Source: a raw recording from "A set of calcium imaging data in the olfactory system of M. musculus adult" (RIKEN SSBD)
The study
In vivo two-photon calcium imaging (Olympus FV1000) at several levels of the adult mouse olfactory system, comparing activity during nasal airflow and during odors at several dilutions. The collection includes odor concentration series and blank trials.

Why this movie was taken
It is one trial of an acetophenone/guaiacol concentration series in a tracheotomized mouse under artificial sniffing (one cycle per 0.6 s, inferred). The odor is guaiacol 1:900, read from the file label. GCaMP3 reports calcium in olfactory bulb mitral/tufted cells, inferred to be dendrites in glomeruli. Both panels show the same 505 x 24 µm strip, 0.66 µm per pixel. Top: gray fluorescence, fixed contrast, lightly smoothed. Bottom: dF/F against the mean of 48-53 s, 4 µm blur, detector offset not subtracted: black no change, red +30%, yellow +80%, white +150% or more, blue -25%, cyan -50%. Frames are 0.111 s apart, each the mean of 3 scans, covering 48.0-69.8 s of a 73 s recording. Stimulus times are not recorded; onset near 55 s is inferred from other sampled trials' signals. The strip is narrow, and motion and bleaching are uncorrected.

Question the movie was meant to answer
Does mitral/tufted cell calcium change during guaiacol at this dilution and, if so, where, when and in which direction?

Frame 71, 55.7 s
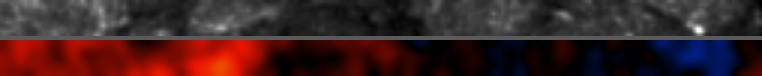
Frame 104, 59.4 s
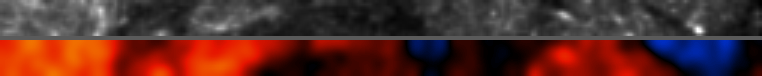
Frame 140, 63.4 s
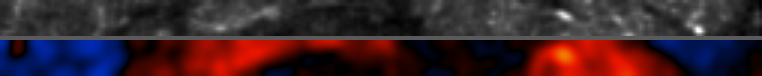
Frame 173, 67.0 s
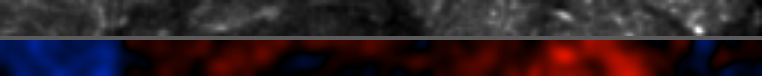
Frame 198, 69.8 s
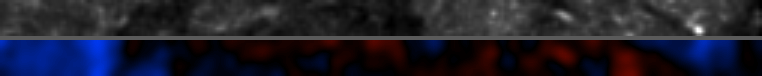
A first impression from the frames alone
Excitation that builds during odor but is largest after the presumed odor offset. Seen: this territory rises only weakly and sniff by sniff up to 61.1 s. It strengthens by 61.6 s, as the end region collapses, is among its strongest at 64.2 s, and is still clearly raised at 66.6 s. From notes: the blank of the same strip shows -5% then +2% here, against +12% then +30% in this trial. GCaMP3 decay alone cannot make a signal grow after its drive stops. Inference: this is an off-enhanced response from release of lateral or periglomerular inhibition, odorant lingering in mucus, or slow recurrent glutamate within the glomerulus. Its growth exactly when a neighbor loses drive is the odd part.

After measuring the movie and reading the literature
Glomerulus responds most after the smell ends
In one guaiacol trial, one patch of smell-processing nerve endings brightened slowly while the odor was presumably on, then roughly doubled its response within about a second of a neighboring patch switching off, and stayed bright for several seconds; why is untested, and about half of the jump could be a change that also occurs without odor.

This rests on one region in one guaiacol trial. The tests that would establish a cause, namely a valve or odor trace, varied duration, repeats, sensory-axon imaging and drug block, cannot be run here.

Glomeruli are round tangles in which sensory axons excite the dendrites of mitral and tufted cells, the bulb's output neurons. This strip crosses several. Under guaiacol 1:900 region A brightens strongly, B moderately and D, the subject, only slowly.

Seen: D climbs from 9% to about 40% over 56-61.2 s, reaches 68% by 61.8-62.4 s, stays near 61% to 64.8 s and is still 42% at 66-67.2 s. The step of 29 points compares with a baseline spread of 1.9 and falls at 61.2 s, close to A's fastest fall at 61.39 s. Only 4 of 28 strip segments behave this way, all within D; none of 28 do in any of the four other movies. Drift is 0.2 um or less, and the indicator decays here in 0.5 s after acetophenone. Frame averaging and display scaling change the percentages, not the shape: both panels agree.

Against an odor-only account: in the blank, C, D and E are also suppressed and then released, about 1 s later. D's release there is 22 absolute units against 42 here, so perhaps half of the step reflects valve, flow or vial. The blank, however, ends near baseline.

Something more seems to hold D up. Its sniff-locked peak was late by 28-61 degrees during odor and still by 25-31 degrees at 61.8-65.4 s. B did the same. Slow changes of mean level do not create such a lag in simulation. But the evidence is thin: each comparison has 3-5 windows and none survives correction for 30 tests; C also lagged during odor; A kept a small shift after it; and blank E shifted early with the same p value of 0.018.

Inferred: guaiacol input to D outlasts the valve, and lifting a suppressive component exposes it, about 45%. Odor passing through a favourable concentration, a valve or flow effect, or a true circuit off-response remain open.

The nearest paper opened, PMC6397952, reports mitral/tufted cells preferring concentration decreases; slow tails, off-responses and non-monotonic glomeruli are also in print. The source paper could not be found or read. What is left as possibly new is a several-second plateau larger than the in-odor response, keeping part of the odor's sniff timing. It is a clear example of a known kind, not an established mechanism.

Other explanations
1. Lingering odor alone passing through a favourable concentration range (non-monotonic or decrement-preferring glomerulus), about 20%. For: weak when guaiacol is presumably high, strong as it falls; persistent lag. Against: no early burst at onset; C and E are released at the same time.
2. Valve, flow or vial change common to trials as the main cause, about 18%. For: C, D and E are suppressed and released in the blank, D by about half the absolute size seen here; B rises by up to 49% in the blank, so that trial is not quiet. Against: blank release is about 1 s later and D ends near 0 to +12%, not +60%; 0 of 28 blank segments match.
3. Circuit off-response, rebound or slow recurrent glutamate without residual odor, about 12%. For: offset locking. Against: 3 s plateau with odor-like lag; after acetophenone D never rises above its in-odor level, though that drive was strong and is not a matched test.
4. Acetophenone carry-over, about 3%. For: D is very sensitive to acetophenone. Against: C and x 300-400, also strongly acetophenone-driven, do not share D's late step.
5. Motion, bleaching, kinetics or scattered light, about 2%: excluded by drift, sign, tau and spatial profile.

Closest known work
Nearest: PMC6397952 (opened, passages), mouse mitral/tufted cells responding to concentration decrements. Same: more activity when concentration falls. Differs: spikes, two-fold steps, measured odor.
PMC4219419 (opened): mitral off-responses occur occasionally, none detected in almost 1000 external tufted cell-odor pairs; some cells rise through a long stimulus. Differs: cells, no link to a neighbor's switch-off.
PMC8059884 (opened): glutamate onto mitral/tufted dendrites can build over sniffs and return slowly after offset. Explains the ramp and tail as input; no offset step in passages read.
PMC11908152 (opened): nearly half of mitral/tufted glomeruli increase then decrease with concentration, modeled with inhibition. No offset jump in passages read.
PMC3578271 (opened): juxtaglomerular off-responses proved by varying duration; other cell class.
PMC3610170 (opened): awake off-signals can follow sniff bursts; here D's rate stays 1.66-1.68 Hz.
PMC8578712 (opened): glutamate-receptor block leaves slow dynamics of glutamatergic drive largely unchanged, against rival 3.
Left as possibly new: a glomerular plateau larger than the in-odor response, with a phase lag that outlasts odor; one example.

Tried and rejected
Motion, repeated frames, saturation. GCaMP decay. Scattered light from A: opposite sign. Single ramp or hinge: worse fit than a step. Slow-envelope origin of the phase lag: 0 deg in two simulations. Exponential decay of D hit the fit bound, not used. First phase windows overlapped; replaced by non-overlapping ones. A repeat guaiacol file was not on offer.
Averaging and display: frames are means of 3 scans, the gray panel is smoothed and contrast-clipped, dF/F is offset-dependent. These affect percentages, not the roughly two-fold late/early ratio, which both panels show. The strip is one optical plane, and the excerpt stops at 69.8 s of 73 s, before D is fully back.

